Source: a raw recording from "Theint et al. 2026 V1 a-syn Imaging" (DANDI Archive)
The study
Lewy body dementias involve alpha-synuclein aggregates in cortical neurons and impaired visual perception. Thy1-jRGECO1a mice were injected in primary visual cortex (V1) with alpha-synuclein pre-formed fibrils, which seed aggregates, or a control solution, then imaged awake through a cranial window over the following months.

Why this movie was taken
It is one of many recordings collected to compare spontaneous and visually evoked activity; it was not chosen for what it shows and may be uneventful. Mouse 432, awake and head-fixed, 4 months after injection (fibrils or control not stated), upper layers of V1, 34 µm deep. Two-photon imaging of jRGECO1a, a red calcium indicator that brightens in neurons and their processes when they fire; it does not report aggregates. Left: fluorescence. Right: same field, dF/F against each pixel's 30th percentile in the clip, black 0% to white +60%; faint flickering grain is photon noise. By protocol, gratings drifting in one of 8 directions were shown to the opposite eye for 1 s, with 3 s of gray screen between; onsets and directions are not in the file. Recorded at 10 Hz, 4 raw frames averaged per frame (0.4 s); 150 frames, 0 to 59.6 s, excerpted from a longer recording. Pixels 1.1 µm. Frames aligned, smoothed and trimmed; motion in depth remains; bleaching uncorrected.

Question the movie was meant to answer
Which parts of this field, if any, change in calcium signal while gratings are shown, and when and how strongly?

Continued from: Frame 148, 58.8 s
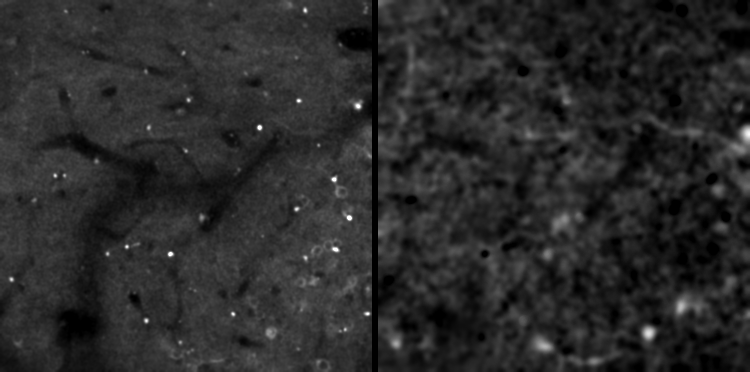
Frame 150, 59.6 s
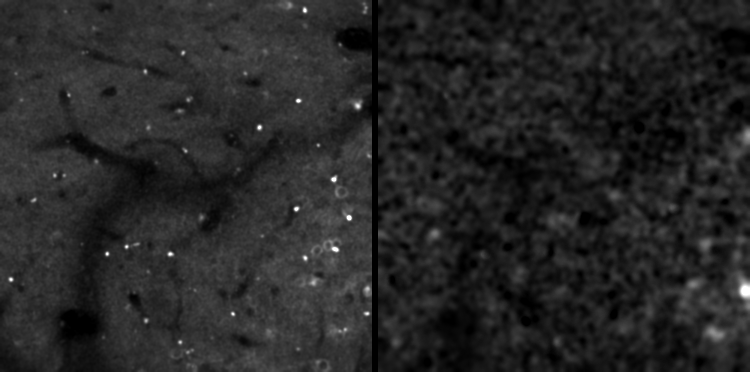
The broad rise partly collapses, and the lower margin neuron then probably fires again. By 59.2 s the thin process leading to the high margin site has vanished, neuropil has fallen from about 9% to 5%, and the cell near the bottom has dropped to a faint trace. The indicator is fast enough to lose most of a signal between frames, so this shared loss could be firing that stops, a return in depth, or both; the disturbed tissue structure at 58.8 s favours some movement. One patch among the right-hand cells fades more gradually, which suggests that it fired a little longer.

At 59.6 s the lower margin site saturates the display, about 53% above its surroundings, with a few weak patches nearby and neuropil up by about 7%. A burst is plausible, though movement may add to it. The high margin site is also raised, 4 s after its rise at 55.6 s.

The lower margin neuron's bursts are scattered through the 4 s cycle, so spontaneous or state-driven firing may dominate there. The high margin site, by contrast, keeps close to whole grating cycles through most of its bouts, which is what a visually driven cell should do even though the stimulus times are not recorded.

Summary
In upper V1, sensory input, recurrent input and behavioural state drive calcium into neuronal cell bodies and processes, which jRGECO1a reports as brief brightening that halves in about 0.11 to 0.18 s [PMC6181368]. Over this minute the network alternated between quiet spells, sparse firing of single cells or small groups on the right, and brief regional or broad neuropil rises, the largest at 2.0, 7.6, 14.0, 16.0, 19.6, 22.4, 24.8 to 26.8, 33.2, 38.8, 48.0 and 58.8 s. The lower margin neuron fired strongest, peaking near 120% at 25.6 s. Other cells burst at 37.2, 45.6 and 58.4 s. A high margin site, a mid-margin site, a cluster of ring-shaped cells and a superficial neurite each fired repeatedly.

Tissue movement overlays some of this, most clearly at 58.4 and 58.8 s. Field-wide falls at 9.2 to 10.0, 21.6 and 34.8 s did not dim the bright puncta, so quieter neuropil or small depth changes are likelier than lost light.

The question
Yes for part of the field, although stimulus times are missing. Among the most active small regions, 22% followed a 4.0 s rhythm, the protocol's grating cycle, against about 3% when the same traces were reordered; no other period from 2.4 to 8.0 s did as well. Two other grating recordings from this mouse also peaked at 4.0 s, while a spontaneous recording from another mouse showed no 4 s rhythm. The clearest sites are the high margin site (rising at 7.6, 19.6, 39.6, 43.6, 51.6 and 55.6 s, by about 20 to 40%), the mid-margin site (20, 24, 28, 32 and 44 s, by about 20 to 30%), the cell cluster (near 25, 33, 37, 41.6 and 49 s, by about 20 to 40%) and the superficial neurite (4.0, 24.0, 28.4, 36.0, 48.0 and 55.6 s, by about 7 to 30%). They skip many cycles, as direction-tuned responses should, but directions are not recorded. Neuropil follows the cycle weakly, by about 4% from trough to peak. The lower margin neuron does not follow it reliably and may fire spontaneously or with behavioural state.

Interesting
1. Different sites keep different phases: the high and mid-margin sites and neurite peak together, the cluster follows about 1 s later, and another lower-right cell comes near 2.5 s. These could be responses to onset, to later parts of the grating and to its end, or recurrent activity. Confidence in the 4 s timing is fairly high, in its cause moderate. Stimulus logs and repeated trials for each direction would test it.

2. A long superficial neurite brightened for single frames at whole multiples of about 4 s, so a visually driven dendrite or axon is likelier than random focus shifts. Confidence is moderate, because movement linked to the grating could mimic it. A calcium-insensitive second fluorophore and running and pupil records would separate these.

3. The whole field, including light over the vessel, also carries a weak 4 s rhythm. It could be neuropil responding, out-of-focus light, or blood vessels: in other awake mice vasomotion can lock to a 0.25 Hz oscillating visual stimulus [PMC11023696]. Confidence in the cause is low. Measuring vessel diameter with a dye alongside calcium would help.

